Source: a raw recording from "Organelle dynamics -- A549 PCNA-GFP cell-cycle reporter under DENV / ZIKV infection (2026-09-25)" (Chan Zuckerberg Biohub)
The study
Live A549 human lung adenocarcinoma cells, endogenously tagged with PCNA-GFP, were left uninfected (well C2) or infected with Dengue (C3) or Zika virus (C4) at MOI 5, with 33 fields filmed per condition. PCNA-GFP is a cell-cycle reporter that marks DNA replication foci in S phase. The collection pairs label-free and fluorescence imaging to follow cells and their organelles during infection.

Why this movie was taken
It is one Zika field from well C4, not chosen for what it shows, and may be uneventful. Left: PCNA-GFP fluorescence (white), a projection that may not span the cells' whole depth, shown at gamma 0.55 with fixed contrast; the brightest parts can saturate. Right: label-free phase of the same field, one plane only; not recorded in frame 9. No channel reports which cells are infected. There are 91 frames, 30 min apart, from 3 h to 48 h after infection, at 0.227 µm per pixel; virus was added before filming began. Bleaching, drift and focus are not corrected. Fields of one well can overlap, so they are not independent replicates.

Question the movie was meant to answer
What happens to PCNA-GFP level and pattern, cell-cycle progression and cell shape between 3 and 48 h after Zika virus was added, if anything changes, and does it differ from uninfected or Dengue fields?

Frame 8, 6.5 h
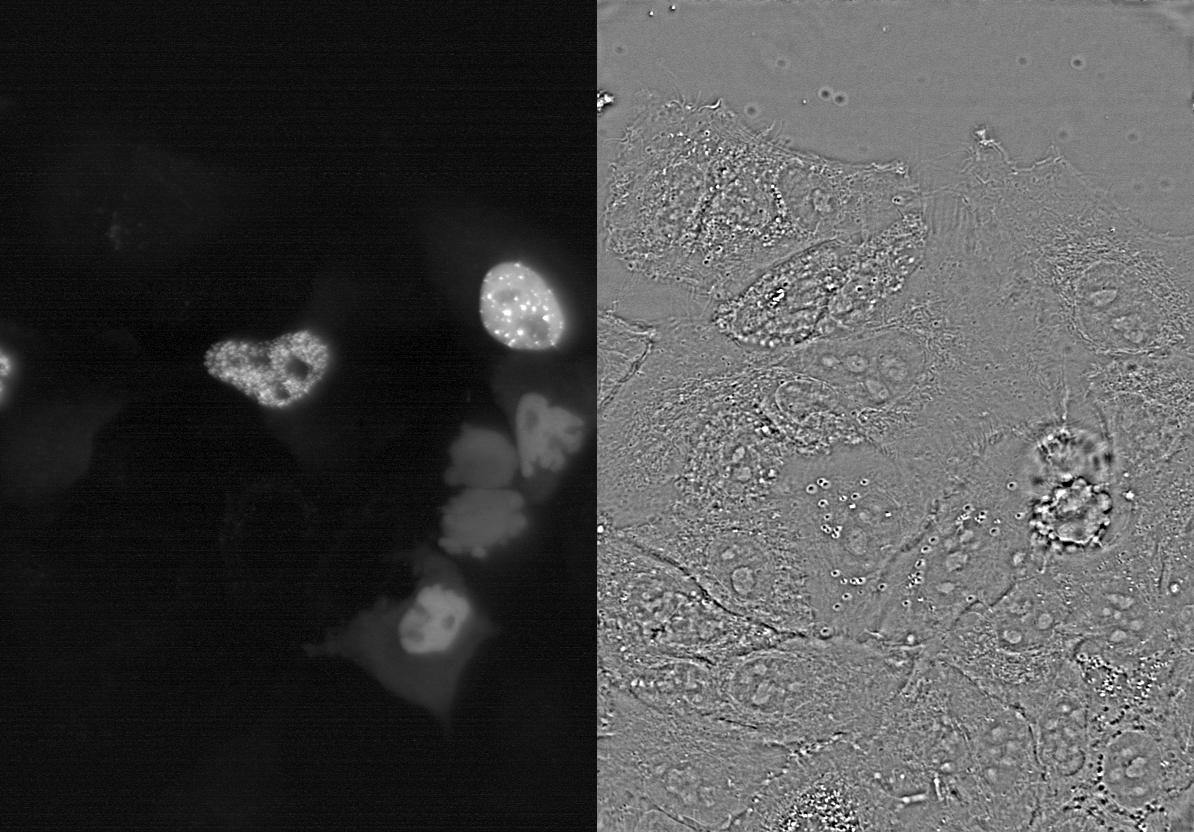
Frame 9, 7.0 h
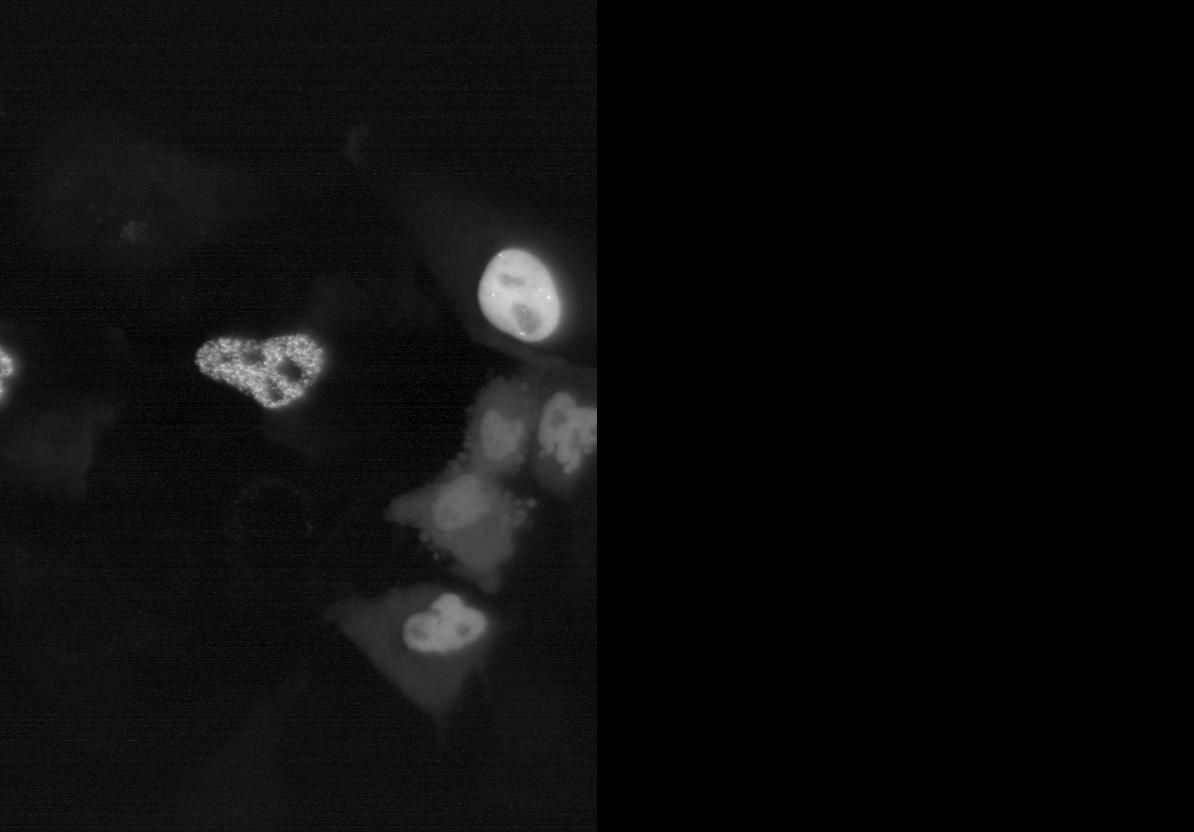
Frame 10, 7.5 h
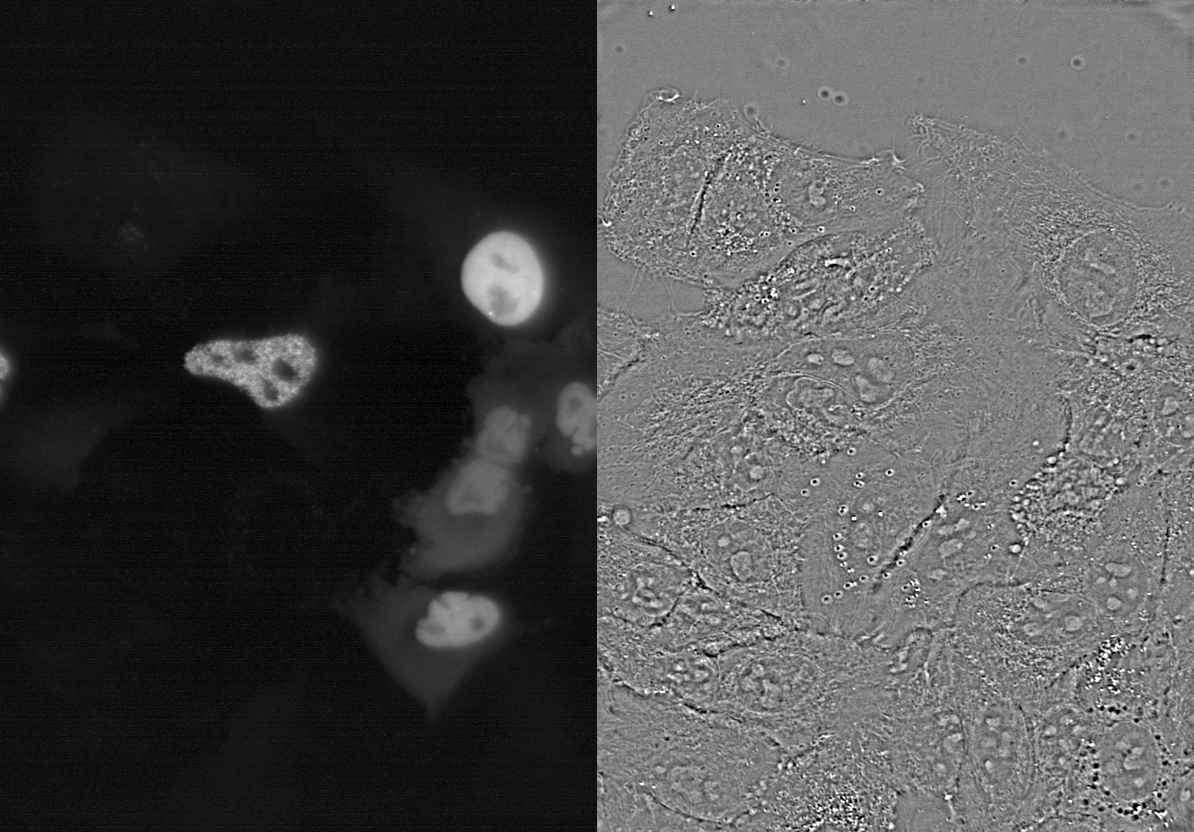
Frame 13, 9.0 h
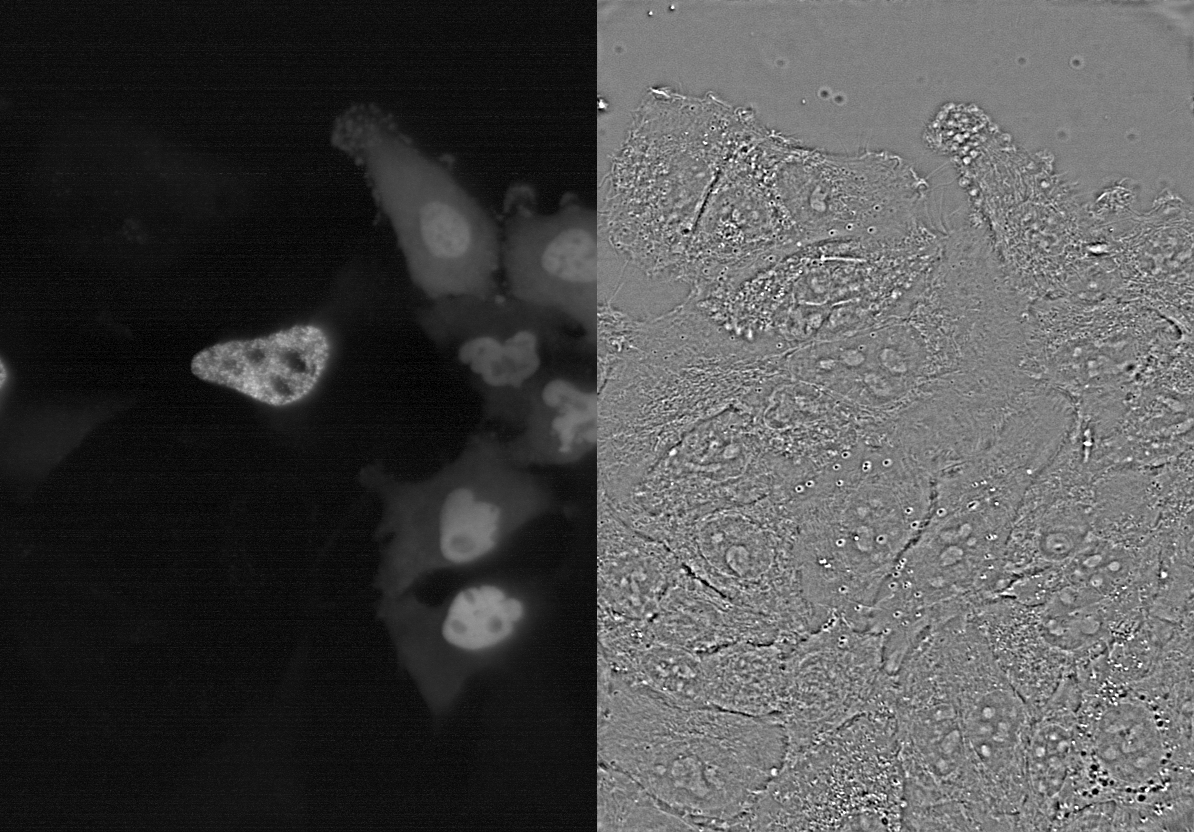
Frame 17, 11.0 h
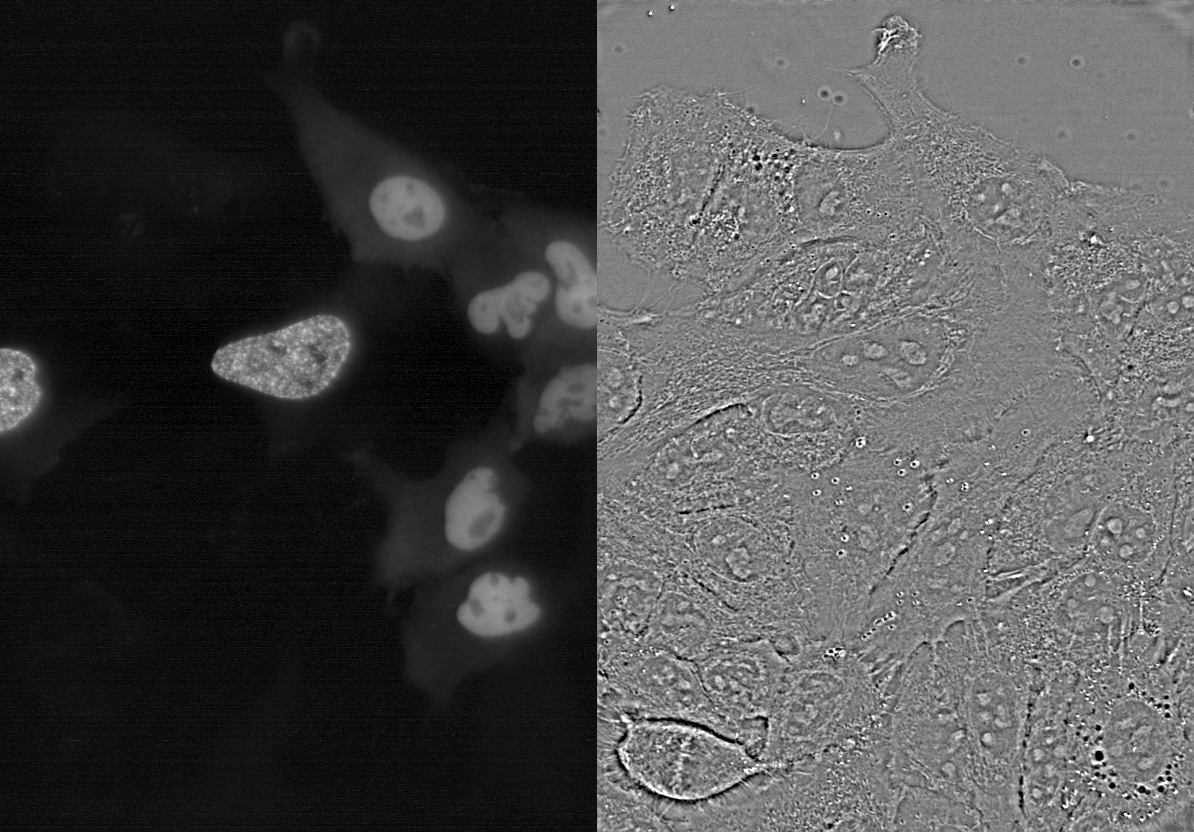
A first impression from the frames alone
All four daughters born 6.5 to 8.5 h after virus addition die without a visible S phase, while the slightly older sister pair replicates and divides. Following nuclei by continuity, the 6.5 h daughters are the lower cell, which leaks at 16.5 h and contracts by 19 h, and the lobed cell, which leaks at 14.5 h, becomes thin-bridged and fragments by 39 h. The 8.5 h daughters are the free-edge cell, which fragments at 26 h, and its curved-nucleus sister, which blebs at 31.5 h. None shows replication foci, although three live about 17 to 32 h after birth. The older pair enters S at 12.5 and 14 h and divides by 29 h. Two of the four cells born near 29 h enter S within about 9 to 11.5 h. So the field-level statement of no uniform G1/S block hides a whole birth cohort that never starts replication. A549 cells have functional p53, so a p53/p21 arrest passed on from stressed mothers is one possibility. Infection acquired in the mothers' S/G2 phase or at mitosis is another. Four cells from two mothers are few, and they are not independent.

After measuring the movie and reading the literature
Skipping DNA replication also happens without Zika
Four cells born soon after Zika virus was added never visibly copied their DNA and later died, but 5 of 14 daughter cells followed in the uninfected well also never started copying, so at most the dying points to the virus.

What the claim needs and lacks comes first. A virus-caused arrest needs more missing S phase than in uninfected cells: tested, not found (6 of 16 Zika daughters enter S, 9 of 14 uninfected, p = 0.27). It also needs to know which cells are infected and whether p21 is high: neither can be tested here.

The description itself is right. Two labelled mothers, in S at 3 h, divided at 6.5 and 8.5 h. Their four daughters can be followed without a break, and 4 of 4 make no replication foci. A focus score stays at or below 0.13, whereas an older sister in the same movie reaches 0.42 in S phase. They die at roughly 19, 26, 32 and 39 h. Two first lose nuclear PCNA; in the lobed cell it falls at about 15 h and partly recovers, which looks like a nuclear-envelope rupture that reseals (inference). The older pair replicates from 12.5 and 14 h and is in mitosis at 28.5 h.

The uninfected well undoes the interpretation. In C2_159 three of four daughters stay free of foci for about 30-34 h, and in C2_347 both daughters of one division do, with equally flat scores (0.07-0.10). That is 5 of 14 over three control fields. In Zika field C4_226, 4 of 4 daughters enter S. This fits print: about a fifth of unperturbed A549 daughters become CDK2-low through p21, and sisters share G1 length and p21 level. Four cells from two mothers are two events.

Against this reading, the raw direction favours a virus effect, and in Zika field C4_355 none of four daughters entered S. A moderate G1 delay is not excluded.

Dying is what may set the Zika fields apart: 6 of 16 daughters died before S, against 0 of 14. By mother this is 3 of 8 against 0 of 7 (p = 0.2), so it is suggestive only. Three of the six died inside the normal 6-17 h delay and are censored. Death is not tied to skipping S: cells that had started S also died in all three Zika fields, and apparently one in C2_347, while two focus-free C4_355 daughters showed no fragmentation. Zika-induced apoptosis in A549 is in print, mainly without RIG-I at low dose; lobed nuclei and death are reported in infected progenitors.

The projection may miss part of the depth, but neighbours show foci in the same frames and the nucleoli are sharp, so it is unlikely to have erased S phase. All Zika fields share one well and all controls another, so well effects remain open. Dengue was not opened. The record comes with no paper. The finding is a true description of a small sample, ordinary in its main point.

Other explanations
R1. Zika delays or blocks G1/S in daughters of exposed mothers. For: 6/16 v 9/14 entering S; C4_355 0 of 4. Against: p 0.27 even counting sisters as independent; C4_226 4 of 4 enter S. About 20%.
R2. p53/p21 arrest inherited from virus-stressed mothers. For: p21 passes through mitosis in print. Against: the same arrest is seen without virus, and no p21 reporter exists here. A mechanism for R1 or for spontaneous arrest; untested.
R3. Death before S was due (censoring). For: A died about 12.5 h and the C4_355 pair about 12.5-14 h after birth, inside the 6-17 h range. Against: B, C and D lived 17.5-32 h. Explains 3 of the 6 deaths before S.
R4. Light or imaging stress. Acts in all wells; may explain arrest. Untested.
R5. Tracking swap, missed foci, focus drift, saturation or projection. Unlikely: continuity is clear, neighbours in the same frames show foci, and the score detects positives in three movies. A projection that misses part of the depth could hide foci in a raised nucleus for some frames, not plausibly in four spread nuclei with sharp nucleoli for 10-30 h.

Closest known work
Nearest: PMC11876327 (opened): A549 with endogenously tagged mRuby-PCNA and a CDK2 reporter; about 21% of daughters go CDK2-low after mitosis, p21-dependently. Same line and reporter type, same no-S daughters; no virus.
PMC5364389 (opened): p21 passes from mother G2 to daughter G1 and correlates between sisters (R = 0.81; G1 length R = 0.53), with single and twin arrests. RPE1, no virus.
PMC7349056 (opened): Zika in A549; apoptosis marked in RIG-I knockouts, little in wild type at MOI 0.1 or lower over 6 days. Population level, no cell-cycle data, lower dose.
PMC9093132 (opened): Zika in neural progenitors gives multilobular nuclei and mitotic catastrophe. Resembles lobed daughter B; different cells, no birth-to-S timing.
PMC5464964 (abstract only): endogenous PCNA as a reporter of phase and quiescence.
Left as new: only birth-to-S-to-death histories of a few A549 daughters after Zika addition, too few to support a virus effect.

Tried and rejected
Identity swap around frames 9-15 and 69-76: checked in zoom with phase, rejected. Missed foci: focus score with positive and negative controls (a check crashed on an empty mask). In a check the C4_355 top-pair scores are unreliable (very small masks in one cell), so those two rest on images. Saturation or frame faults: no repeated frames, few saturated pixels. Birth-time rule: rejected, since C4_226 daughters born 12.5-16 h enter S and C2_159 daughters born about 14 h without virus do not. 'No S predicts death': rejected, since two C4_355 daughters born about 11 h stay focus-free and unfragmented to the end or the field edge (frame 84), and uninfected no-S cells survive.
Not done: Dengue comparison (five-movie limit), blinded scoring, lineages in all 99 fields, infection or p21 readout. Counts are by eye by one observer; daughters leaving the field and late births were excluded; the C2_347 bottom pair is near the edge.

